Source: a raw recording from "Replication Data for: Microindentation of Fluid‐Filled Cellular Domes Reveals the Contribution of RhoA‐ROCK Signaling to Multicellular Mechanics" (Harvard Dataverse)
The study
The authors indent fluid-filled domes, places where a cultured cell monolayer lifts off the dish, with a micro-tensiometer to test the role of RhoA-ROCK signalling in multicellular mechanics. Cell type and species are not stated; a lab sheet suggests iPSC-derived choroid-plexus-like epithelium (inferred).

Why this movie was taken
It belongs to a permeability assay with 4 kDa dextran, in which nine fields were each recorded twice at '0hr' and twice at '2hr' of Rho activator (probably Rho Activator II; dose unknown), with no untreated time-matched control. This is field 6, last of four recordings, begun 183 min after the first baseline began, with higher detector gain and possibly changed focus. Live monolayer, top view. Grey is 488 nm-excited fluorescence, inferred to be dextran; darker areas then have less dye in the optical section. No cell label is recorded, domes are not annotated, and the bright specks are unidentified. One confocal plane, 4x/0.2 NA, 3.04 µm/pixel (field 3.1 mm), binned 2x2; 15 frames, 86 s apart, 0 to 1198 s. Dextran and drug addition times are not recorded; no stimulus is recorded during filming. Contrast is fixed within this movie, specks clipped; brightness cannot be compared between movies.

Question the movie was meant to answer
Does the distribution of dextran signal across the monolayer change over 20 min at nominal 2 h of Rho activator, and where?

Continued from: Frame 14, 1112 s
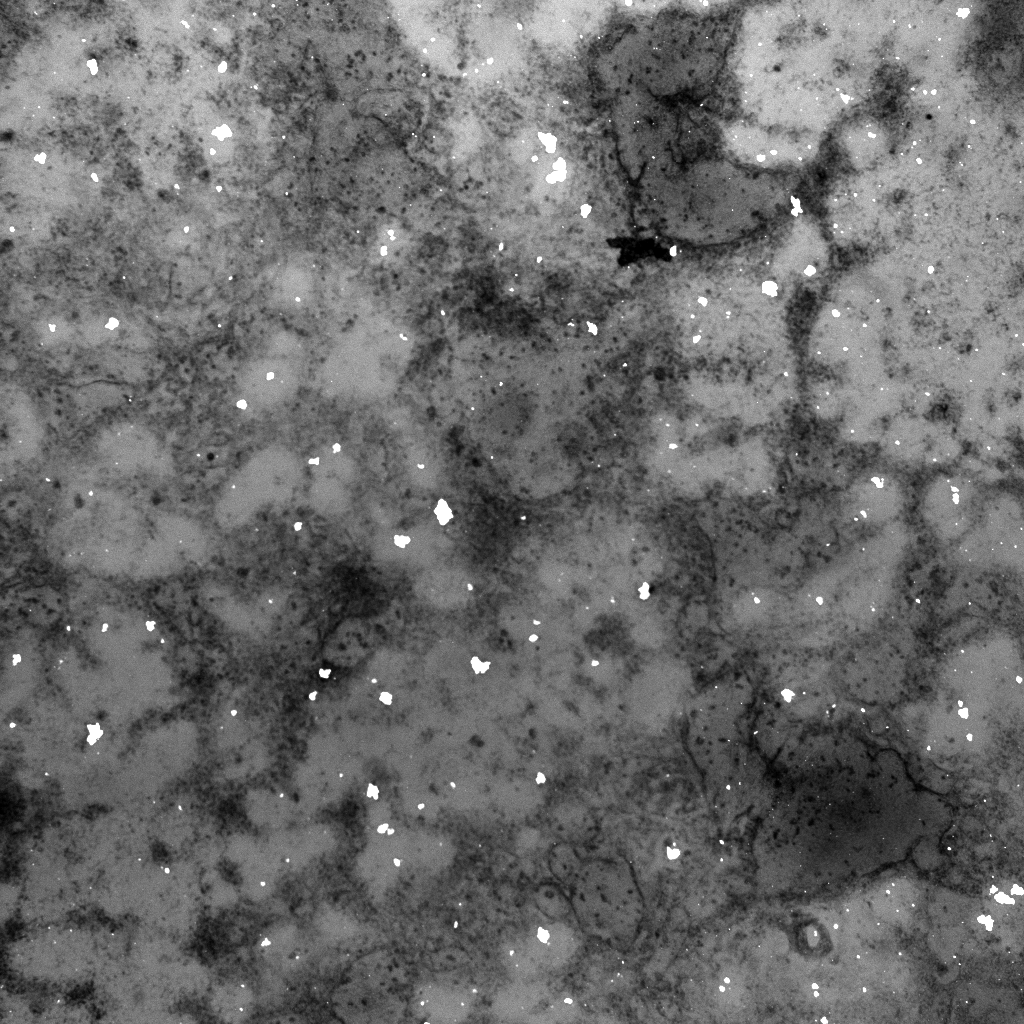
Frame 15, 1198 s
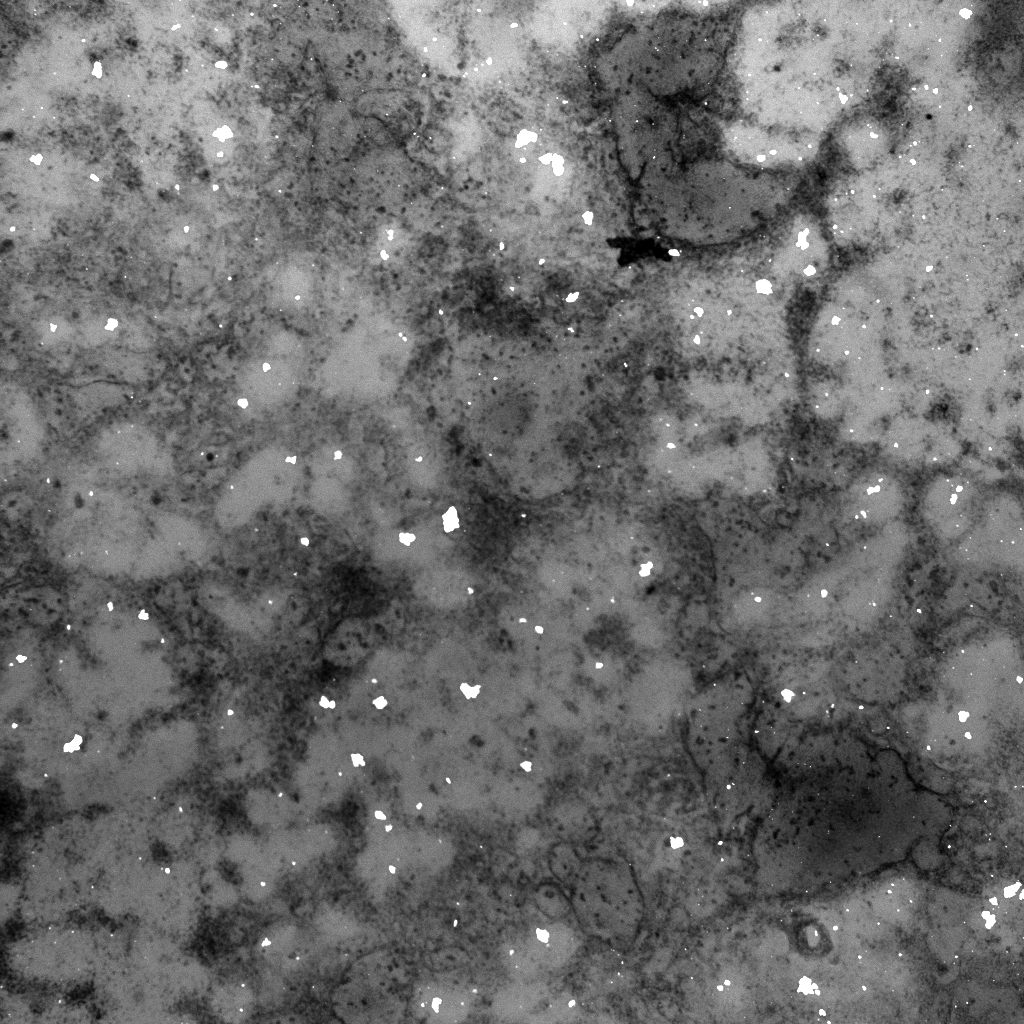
The sheet ends the recording with its layout intact but its dye partition weakened. Over 20 min the lower-right core rises from about 18% to 24% of the signal in the dye-rich patches, a relative gain near 37%; the whole compartment gains about 20% and the upper one about 8%, against 3 to 4% in equally dim tissue. Opaque debris beside the upper compartment does not brighten, which argues against a general haze. Fixed features on the compartment shift by only about 2 µm, so slow entry of dextran is more likely than collapse, though a small change in height could contribute. Free dextran could have spread roughly 500 µm in that time, so the remaining contrast still implies restricted exchange or tissue height. Without an untreated time-matched control, the leak cannot be assigned to RhoA.

The loose bodies still move independently. At the mottled cells, one travels about 95 µm and touches a smaller body, leaving the dark tissue beneath unchanged. Lower down, the contact reported at 1112 s has already parted. The largest mid-field body slows to about 0.4 µm/s, while others cover 80 to 110 µm in different directions. Temporary sticking in local flow or ciliary self-propulsion remain unresolved explanations.

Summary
This living epithelial sheet, probably choroid-plexus-like, separates the medium from the fluid beneath it. In epithelia generally, ion transport draws water across while tight junctions limit its return, so trapped fluid can raise domes. RhoA-ROCK-driven myosin tension can stabilise junctions or pull them open; in intestinal epithelium ROCK activation raises junctional permeability (PMC7278945).

From 0 to 1198 s the sheet kept one layout: dye-rich patches, mottled dye-poor tracts, and two larger dye-poor compartments with fold-like borders. Nothing collapsed or contracted, but the compartments slowly gained dye signal. The lower core rose from about 18% to 24% of the dye-rich signal, fairly steadily after the first few minutes; the upper compartment gained about 8% relative to those patches and equally dim tissue 3 to 4%. Slow dextran entry into standing domes is the likeliest reading, although a small height change could add to it and no side view proves they are domes.

Loose bodies moved, some at 1 to 2 µm/s, in unrelated directions above still cells. They met and parted: a mass beside the upper compartment held together from about 685 to 941 s, then split by 1027 s. Local flow with sticking or ciliary self-propulsion could explain this.

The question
Yes: if the grey signal is dextran, its distribution changes over 20 min, mainly inside the lower dye-poor compartment and weakly in the upper one. Relative to the dye-rich patches, the lower core gains about 8% by 342 s, 15% by 513 s, 20% by 685 s, 30% by 1027 s and 37% by 1198 s. The change is too gradual to catch the eye between frames, and the sheet's outlines do not move. Opaque debris stays dark, so a general haze does not explain it.

An earlier baseline recording of this field adds a larger change: a strongly dye-poor dome nearly 0.9 mm long lay mid-field, and its place is now almost as bright as its surroundings. That dome had collapsed or filled before this movie began, though focus may also differ. Dye-poor compartments in other fields at nominal 2 h also gained signal, mostly 5 to 20% in 20 min, while baseline domes in another field gained about 5 to 7% in 9 min. Some entry therefore occurs at baseline too. The rates come from different fields and times after dye addition, and no untreated time-matched control separates drug from time, so the movie shows slow loss of dye exclusion but not that Rho caused it.

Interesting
1. Some loose bodies travel and tumble independently, while another beside the lower compartment stays almost fixed. They could be detached ciliated clumps, since young human stem-cell-derived choroid plexus cells can have motile cilia (PMC12134268), or debris carried by local flow and sometimes caught on cells. I am sure of the motion, unsure of the cause. Faster imaging with inert beads, a live-cell dye and cilia labelling would separate these.

2. The lower compartment brightens within its fold-like borders yet keeps a soft-edged dark core. Its darker half gains nearly the same amount everywhere, as expected if entering dye mixes inside a closed space, while the core shape probably reflects height. My confidence in a slow leak is moderate. Z-stacks with a membrane label, then photobleaching of dextran there, would test height and exchange.

3. A dye-poor ring near that compartment surrounds a bright centre with a fixed body and persists from 0 to 1198 s. It is not seen at this place in the earlier baseline recording, so it either formed in between or came into focus. It might be a small cyst, a fold or a pit trapping debris. The structure is clear, its identity a guess. High-resolution z-stacks with ZO-1 and actin staining would show whether polarised cells line a lumen.

